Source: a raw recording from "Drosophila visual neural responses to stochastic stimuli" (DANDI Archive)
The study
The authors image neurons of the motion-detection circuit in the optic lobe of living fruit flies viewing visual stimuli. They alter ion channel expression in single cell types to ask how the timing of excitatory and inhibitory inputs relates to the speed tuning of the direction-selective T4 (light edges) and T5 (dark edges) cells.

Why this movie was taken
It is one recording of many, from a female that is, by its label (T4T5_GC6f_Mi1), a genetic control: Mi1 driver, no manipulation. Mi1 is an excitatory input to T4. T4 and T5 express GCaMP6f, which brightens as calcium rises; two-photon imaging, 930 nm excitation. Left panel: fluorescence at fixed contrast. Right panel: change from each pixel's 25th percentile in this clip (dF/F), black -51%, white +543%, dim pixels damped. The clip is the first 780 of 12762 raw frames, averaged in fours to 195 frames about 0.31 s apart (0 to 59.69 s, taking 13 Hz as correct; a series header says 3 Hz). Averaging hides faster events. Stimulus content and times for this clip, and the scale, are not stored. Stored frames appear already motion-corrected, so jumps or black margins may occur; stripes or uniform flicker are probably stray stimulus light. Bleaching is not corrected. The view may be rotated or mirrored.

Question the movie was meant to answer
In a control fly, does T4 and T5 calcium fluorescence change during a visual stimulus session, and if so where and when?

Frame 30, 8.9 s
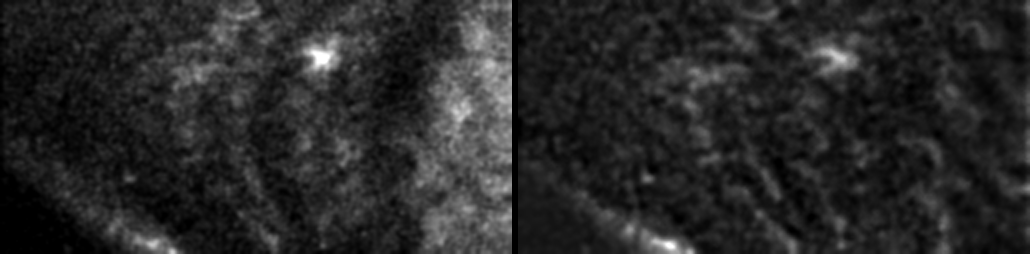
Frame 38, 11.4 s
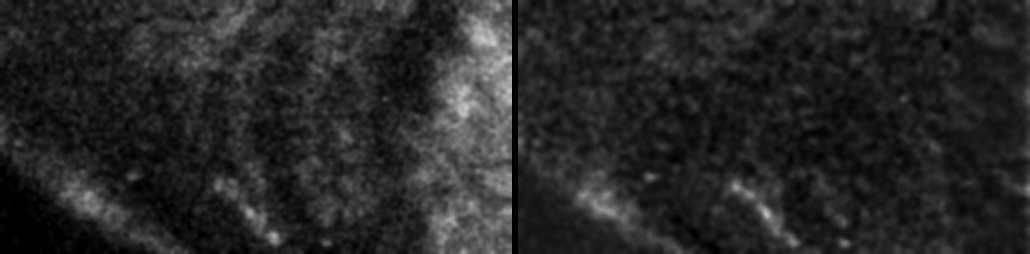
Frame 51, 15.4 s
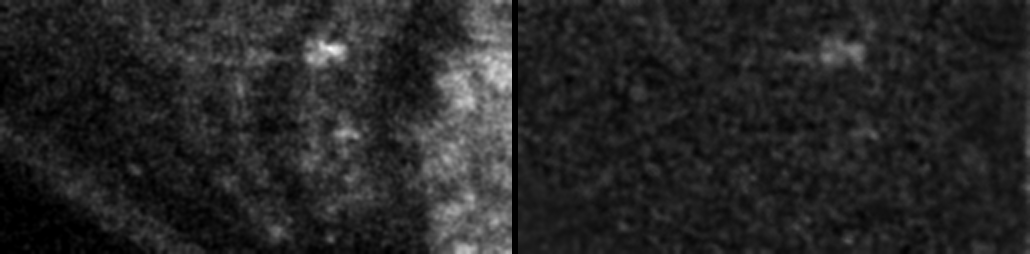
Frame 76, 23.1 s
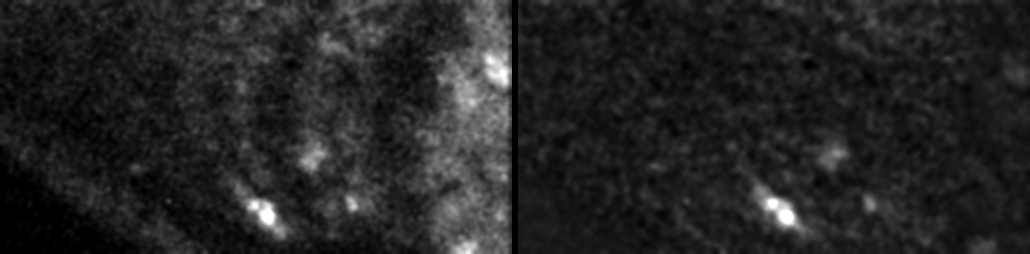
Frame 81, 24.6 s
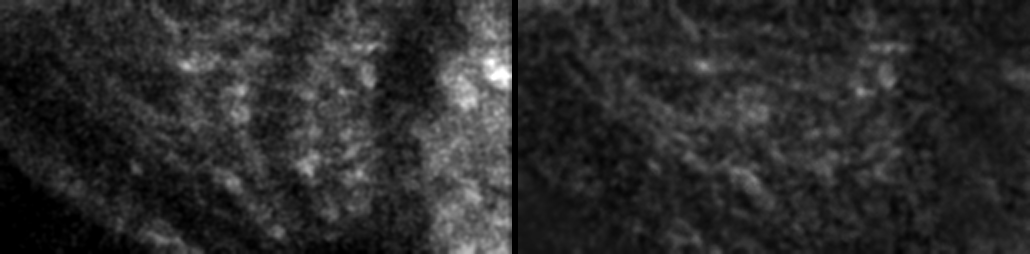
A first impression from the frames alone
The 24 s repeat may hide a 48 s cycle of alternating directions. Frames: the beaded process at the tapered end of the margin-side band takes part near 11.1-11.7 s and again at 58.8-59.7 s, in the same order, 48 s apart. It is absent around 35 s, when the second wave instead crosses the inner bands toward the tapered end. The glow-falling response runs away from the tapered end at 23 s and toward it at 46 s. Inference: the timing of the drive repeats every 24 s, but direction or pattern may alternate, giving a true period of about 48 s. The notes treated the 8, 32 and 56 s responses as alike. Against this, the first wave of each glow-rising response runs midway to far end every time, so only part of the stimulus would alternate, or successive stimuli are simply different.

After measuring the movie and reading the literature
Successive sweep responses differ; 48 s cycle unproven
In a fly watching what look like slow light and dark sweeps, one nerve process answers the first and third light sweeps but hardly the second; the third response resembles the first more than the second in this fly and one other of five usable flies, which suggests that the pictures changed from sweep to sweep but does not prove a 48-second cycle.

The test that would decide the matter, comparing responses at 24, 48 and 72 s over the full recording or against a stimulus log, cannot be run. This clip has three light events, the last cut short, and two dark ones. What follows concerns resemblance, not a period.

T4 answers light edges and T5 dark edges, and cells of both types with the same preferred direction end in the same lobula plate layer (PMC5582866). One site should thus answer light and dark edges moving the same way. In the main movie the beaded process stands out in the first light event, the dark event after it and the third light event (4.2, 22.2 and 7.4 SD), and not in the second light or dark event (1.6 and 1.5 SD). Its course repeats 12.0 s later and again 47.7-48.0 s later, though a longer window gives only 0.24 for the latter, and a weak version of the course can be found in the second light event (0.51). The described dark waves, away from and then toward the tapered end, are visible, once each.

The whole pattern of the third light response resembles the first more than the second in 2 of 5 usable flies: main (0.74 against 0.50 and 0.57) and rec_15983080 (0.78 against 0.59 and 0.51). It does not do so reliably in the other three. Light and dark responses of the same pair are more alike than crossed pairs in 4 of 5 flies, although the same-pair values in the two best flies are near zero. This suggests that pairs differ from one another.

Whether the third sweep repeats the first is open. Its stray light is later at one level (35% of plateau) in 5 of 5 flies, but at 20% in 4 of 5 and at 50% in only 2 of 5; outside-tissue corners give the same mixed answer. In main the first four frames look like the second response, while in rec_15983080 all twelve look like the first.

The likeliest account, inferred, is a scripted series of edges with changing directions, perhaps more than two; alternation of two directions and a shuffled order remain possible. Opening a T4/T5 session with edges in four directions is published practice (PMC13211874). The source paper could not be read. Nothing biological is left as new. The practical caution is that the 8, 32 and 56 s responses in this fly should not be averaged as repeats until the log has been checked.

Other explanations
(a) Two directions alternating, 48 s cycle (first reader): about 25%. For: E1-E5 most alike in 2 of 5 usable flies; process in E1, E2, E5 only (1 fly), with E1-E5 at 47.7-48.0 s. Against: not shown in 3 of 5 usable flies; E5 stray light late at 35% in 5 of 5 flies, though not at every level; early E5 resembles E3 in main (4 of 4 frames).

(b) Shuffled edges with fixed timing: about 20%. For: pseudo-random presentation of edge directions is used in PMC13211874. Against: nothing measured here; order was not compared between flies.

(c) The same stimulus each time, with trial variation, adaptation or movement: about 14%. For: image jumps in E4; E3 course of the process still correlates 0.51 with E1; stray-light differences depend on the level chosen. Against: process 22.2 SD in E2 and 1.5 SD in E4; paired maps exceed crossed maps in 4 of 5 flies.

(d) A rhythm of the neurons themselves: under 1%. Against: background light outside the tissue follows the same 24 s timing.

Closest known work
Nearest, PMC13211874 (passages opened): T4/T5 sessions start with ON and OFF edges moving in four directions at 20 deg/s to select ROIs; each direction at least twice, pseudo-random. Same: light and dark edges at the start of a T4/T5 session, as is likely here. Differs: another setup, and the schedule here is unknown. Left as new: nothing biological, only a guess at this recording's schedule.

PMC5582866 (passages opened): T4 and T5 of the same preferred direction share a lobula plate layer. It explains why one site could answer a light and a dark edge. Differs: known stimuli.

PMC5047565 (passages opened): each motion direction gives its own T4/T5 terminal map. Differs: gratings with known directions.

PMC9474608 (source paper): could not be opened.

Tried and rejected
COULD RAW-DATA HANDLING PRODUCE IT? Averaging four frames limits timing to 0.31 s, so lag differences of two or three frames (48.0 against 48.6-48.9 s) and single-step stray-light delays are near the limit; it cannot make a process appear in E1, E2 and E5 only. Excerpting is the main weakness: it leaves one 48 s pair and cuts E5 short, and by itself could make chance resemblance look like a cycle. One optical plane: a brain shift could take the process out of focus, especially in E4, where the image jumps; this was not excluded. The dF/F panel was not used. Times assume 13 Hz.

Rejected: light-event latency correlations (0.70-0.87 for every pair in two flies) do not separate 24 from 48 s. Fixed dark masks failed on black margins. A check lags of 48.62 s at the search limit were repeated with shorter windows. Dark fall times disagree between flies. An opposite E2/E4 latency order in rec_15983080 (r = -0.72) uses 680 dependent pixels, and main gives +0.69, against it. My first report called the stray-light delay firm in all flies; the level-by-level counts and outside-tissue corners do not bear that out.

